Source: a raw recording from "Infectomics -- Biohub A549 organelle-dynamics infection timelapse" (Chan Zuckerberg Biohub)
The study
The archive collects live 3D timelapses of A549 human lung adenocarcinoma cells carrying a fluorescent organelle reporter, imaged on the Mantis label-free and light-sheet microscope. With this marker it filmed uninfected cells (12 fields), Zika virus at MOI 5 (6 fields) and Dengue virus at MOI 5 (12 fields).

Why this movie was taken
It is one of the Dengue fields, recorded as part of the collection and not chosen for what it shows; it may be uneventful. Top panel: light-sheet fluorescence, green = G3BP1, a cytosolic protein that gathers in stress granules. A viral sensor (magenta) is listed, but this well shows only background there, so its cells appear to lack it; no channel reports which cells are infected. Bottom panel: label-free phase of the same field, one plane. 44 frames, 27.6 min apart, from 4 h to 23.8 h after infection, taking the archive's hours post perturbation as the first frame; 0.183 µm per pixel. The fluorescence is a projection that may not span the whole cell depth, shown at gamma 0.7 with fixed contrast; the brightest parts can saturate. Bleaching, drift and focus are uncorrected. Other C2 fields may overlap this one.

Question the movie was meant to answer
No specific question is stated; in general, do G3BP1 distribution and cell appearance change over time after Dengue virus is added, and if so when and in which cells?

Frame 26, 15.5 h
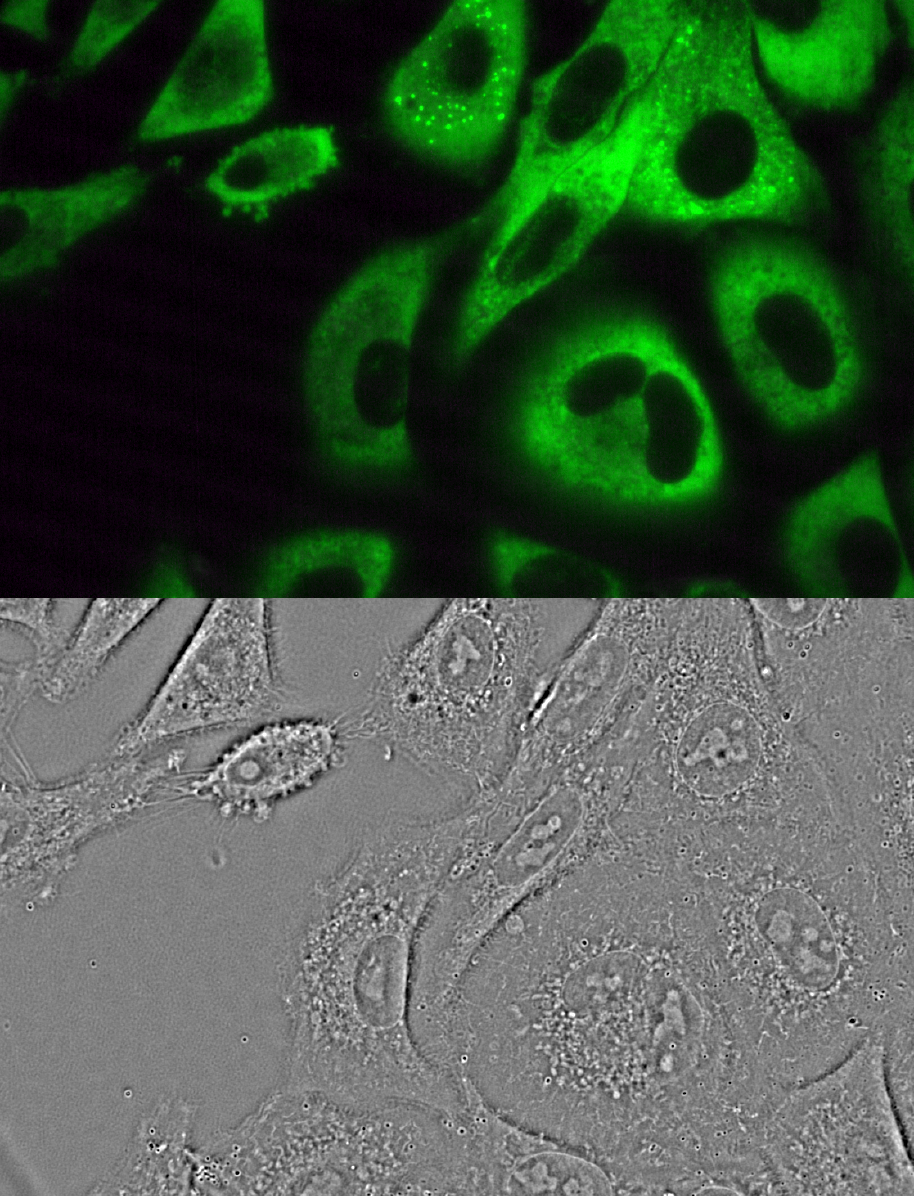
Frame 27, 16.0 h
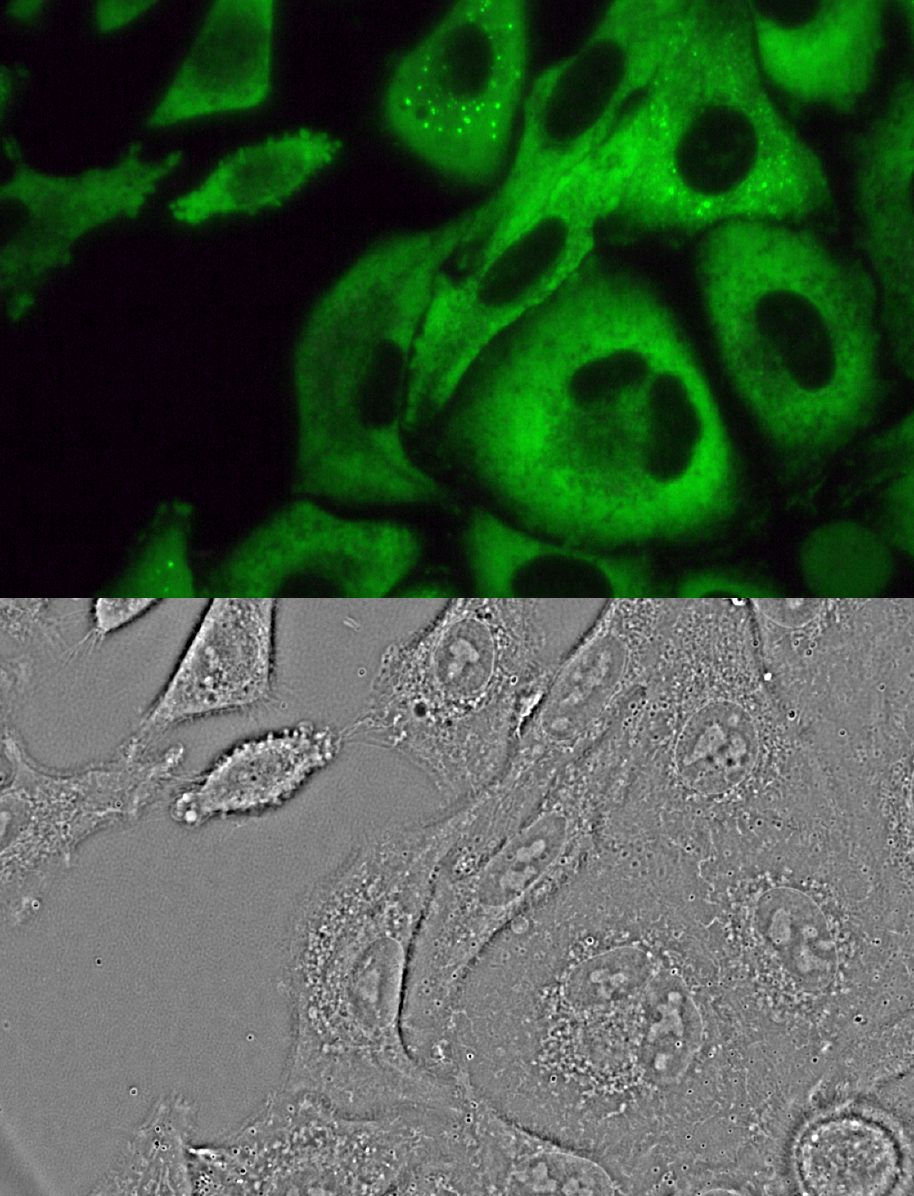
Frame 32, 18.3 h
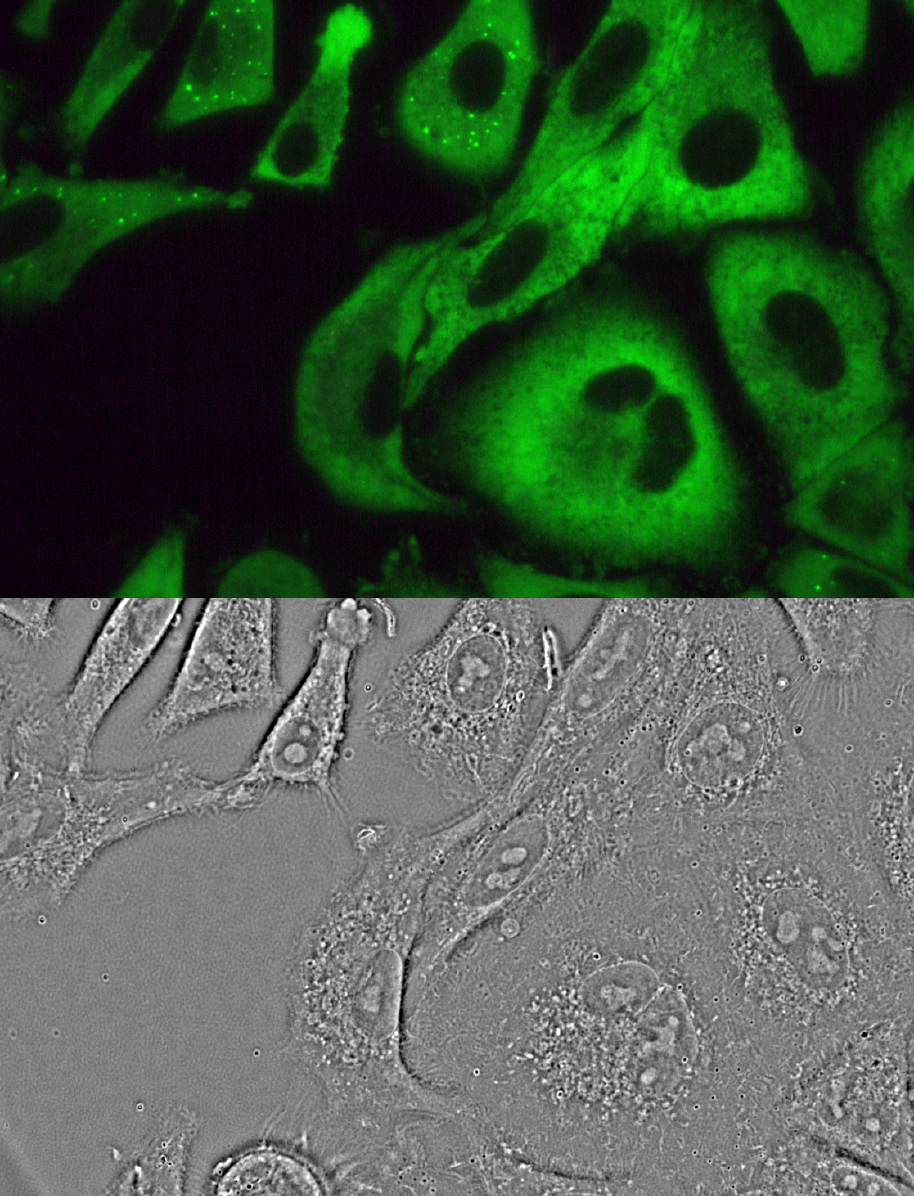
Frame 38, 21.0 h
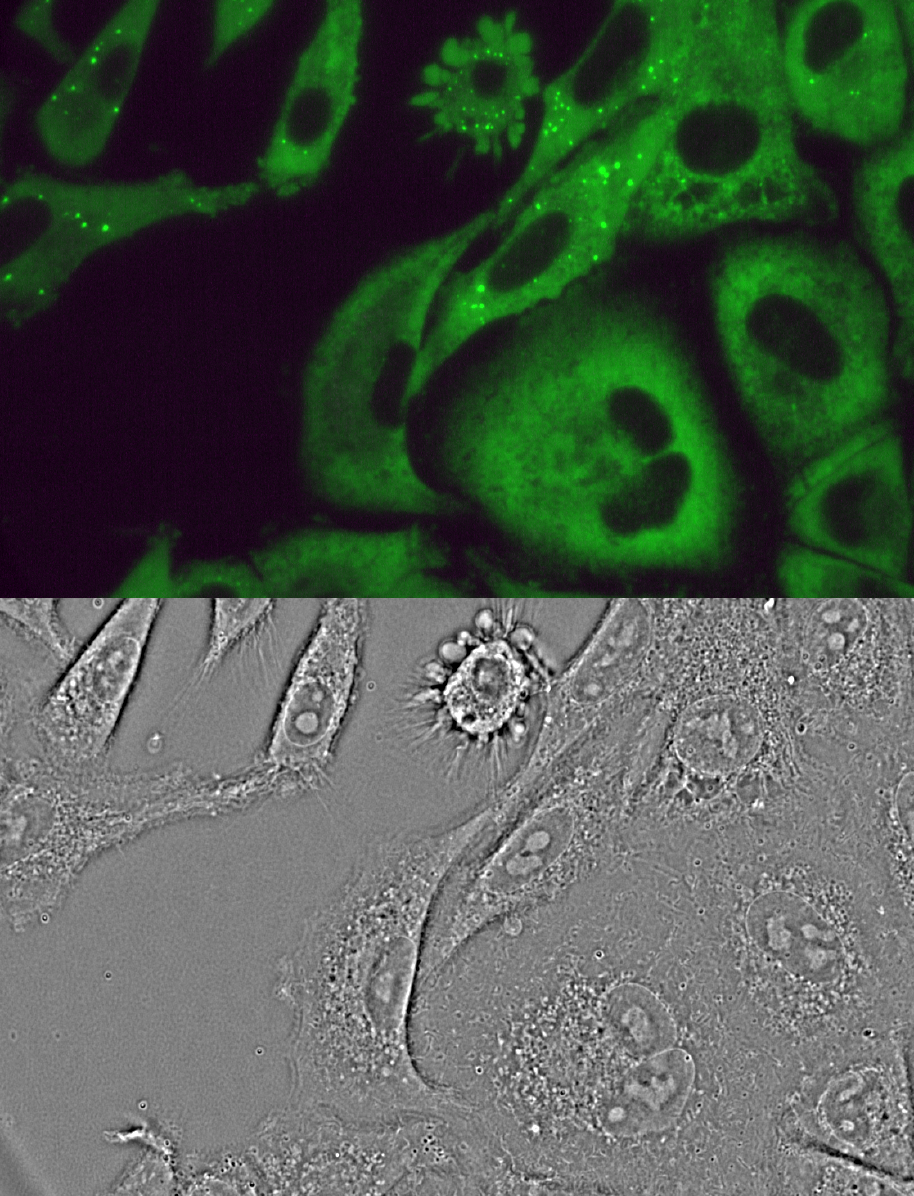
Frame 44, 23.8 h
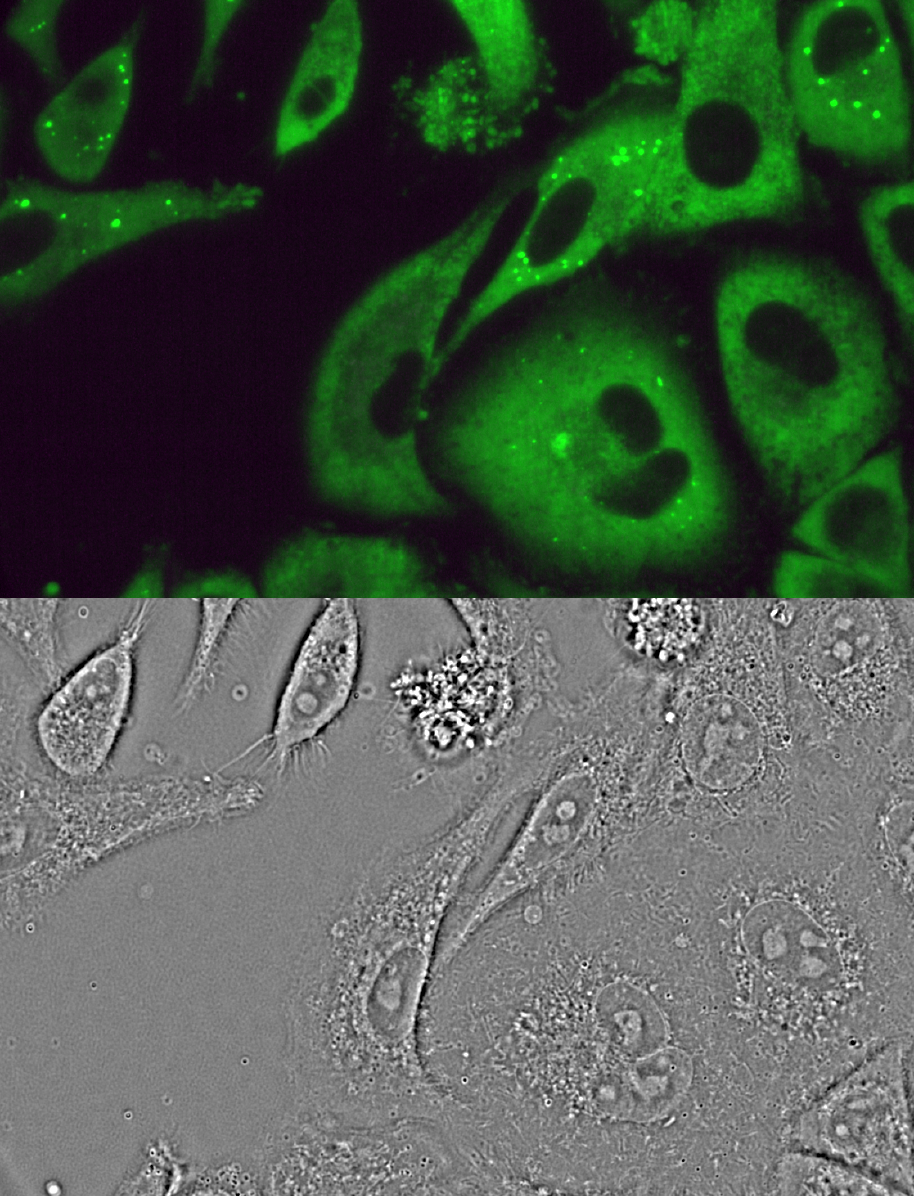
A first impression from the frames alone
Reversible perinuclear vacuolation precedes the cell's apparent second granule response. Seen: a row of phase-dark, G3BP1-excluding vacuoles appears beside the nucleus by 19.2-19.7 h, turns the cytosol into a net by 20.1-21.5 h, and mostly clears by 23.8 h while the cell stays spread. The vacuoles come before the puncta at 20.1 h. The raised plane at 19.7-20.1 h cannot explain them, because they persist after focus returns and appear in phase. Known: some flaviviruses, notably Zika, can cause ER-derived, paraptosis-like vacuolation. Inference: ER swelling and stress, perhaps through PERK rather than PKR, could come first here, and its recovery would be unusual if paraptotic. Endosomal or osmotic swelling would look similar.

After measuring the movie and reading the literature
Dengue-exposed cell fills with vacuoles, then clears
About 20 hours after dengue virus was added, one spread-out lung cell rapidly developed clear bubbles beside its nucleus that had almost gone four hours later with the cell still spread, but it had already shown stress-granule-like dots five hours earlier, and it is the only cell in which this clearing was seen.

Not tested, and needed for any cause: compartment marker, infection marker, other focal planes, inhibitors, longer filming. My automatic scores could not separate controls from infected fields, so comparison with controls is visual and covers two fields of one well.

The event itself is real, in one cell. Between 19.2 and 19.6 h, clear cavities appear beside the nucleus of a well-spread A549 cell exposed to dengue virus. They exclude G3BP1 and look dark and smooth in phase, with thin strands between them. Holes rise from 0.06 to 0.28 of the ring below the nucleus in one frame, peak at 0.35 at 20.1 h and return to 0.06 at 23.8 h. Phase texture rises and falls too, and nuclear sharpness is unchanged at onset. The cavities are not a focus artefact. Part of the clearing could be: phase is one plane, the projection may be incomplete, and phase sharpness and nuclear area drift during the event. The clearing is gradual in both channels, which favours a real change.

The ordering claim does not hold well. The cell showed puncta at 14.6-16.9 h, five hours before any vacuole. A second set is brightest at 20.1 h, zero to one frame after the vacuoles. Spot counts outside the net are not clearly above baseline; only their contrast is. Some dots are probably cytosol pinched between cavities.

Elsewhere, one cell in a second field of the same well vacuolates from 22.4 h, with cavities against the nuclear rim and no granules; filming ended too soon to see its fate. At least three Zika cells vacuolate, and one stayed vacuolated as long as our cell took to clear. Clearing was thus seen in one of five vacuolated cells. In a third dengue field many cells carry granules and none is seen to vacuolate. Uninfected cells show only isolated round vesicles at the frames inspected.

I read this as swelling of a perinuclear membrane compartment, probably ER, by resemblance to the ER-derived vacuolation described for Zika. Endosomal swelling, or a passing osmotic or neighbour-induced response, remains open: cells bleb or break up beside both dengue cells just beforehand. PERK involvement is untested; dengue is reported to block eIF2alpha phosphorylation in Huh7 cells.

No paper accompanies the record. Flavivirus vacuolation is known; what is left as new is clearing without death in one dengue-exposed epithelial cell, and the main Zika paper could not be read. An ER-lumen marker with an infection reporter, filmed past 24 h, would count how many vacuolated cells recover.

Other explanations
1. Macropinosome, endosome or lysosome swelling (about 25%). For: round phase-black vesicles occur in uninfected A549. Against: those are isolated and round, while these appear together, angular and septate. Untested: no marker.
2. Transient osmotic, mechanical or light-induced swelling, perhaps set off by a neighbour (about 20%). For: cells bleb or break up beside both Dengue cells at f33, before vacuolation. Against: other neighbours in the same light do not vacuolate; nothing similar noticed in sampled uninfected frames.
3. Projection or focus artefact. As the cause of the vacuoles: under 3%, since the single phase plane and the fluorescence agree over eight frames. As the cause of part of the apparent CLEARING: about 15%. Phase is one plane and the projection may not span the cell, so cavities could have moved out of both; late phase sharpness and nuclear area do change. Against: clearing is gradual, in both channels, with the nucleus still sharp in outline.
4. The second puncta are mostly cytosol nodes between vacuoles (about 40%). For: spots rise together with the net at f35 and persist with it. Against: bright spots above the nucleus, outside the net, at f36.

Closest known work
Nearest that I opened: PMC6971992 (passages read), a review stating that time-lapse and EM show extensive ER-derived vacuoles in Zika-infected cells, ending in paraptosis-like death. Same: vacuolation in flavivirus-exposed cells. Differs: Zika, lethal. Left as new: clearing without death in 1 dengue-exposed cell.
PMC7508361 (passages read): Zika-infected myoblasts, caspase-independent paraptosis-like vacuolation at 48 h, by EM. Differs in cell, virus and outcome.
PMC8121593 (passages read): dengue exposure vacuolates monocytic phagocytes in whole blood without further viral replication. Same virus; different cells and mechanism.
PMC5225315 (passages read): dengue in Huh7, no SGs detectable in its analysis, though it cites few sporadically oscillating SGs; blocks eIF2alpha phosphorylation. No link to vacuoles in the passages read.
PMC9267113 (abstract only): drug-induced methuosis in A549, the macropinosome rival.
Monel et al. 2017 (PMC5470047): tried, not in the open collection; the primary Zika report, so whether it tested dengue or saw reversal is unknown to me.

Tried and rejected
Field-wide hole-cluster detectors: the first did not separate known vacuolated cells from uninfected fields (maximum cluster 8 in the main movie, 7 and 8 in uninfected); the second returned no output. A per-nucleus joint score ranked the known vacuolated cells first in two Dengue fields (0.138, 0.141) but was higher in uninfected fields (0.153, 0.179), in the non-vacuolated Dengue field (0.182) and in Zika (0.183), where its top hit was not one of the vacuolated cells. Hits inspected in controls were cell edges and thin rims. No automatic measurement therefore supports a difference from controls; it rests on visual inspection of sampled frames, unblinded. Second-wave puncta inside the vacuolated crescent were rejected as a count because strands score as spots. The viral-sensor well C4 was not opened (five-movie limit).

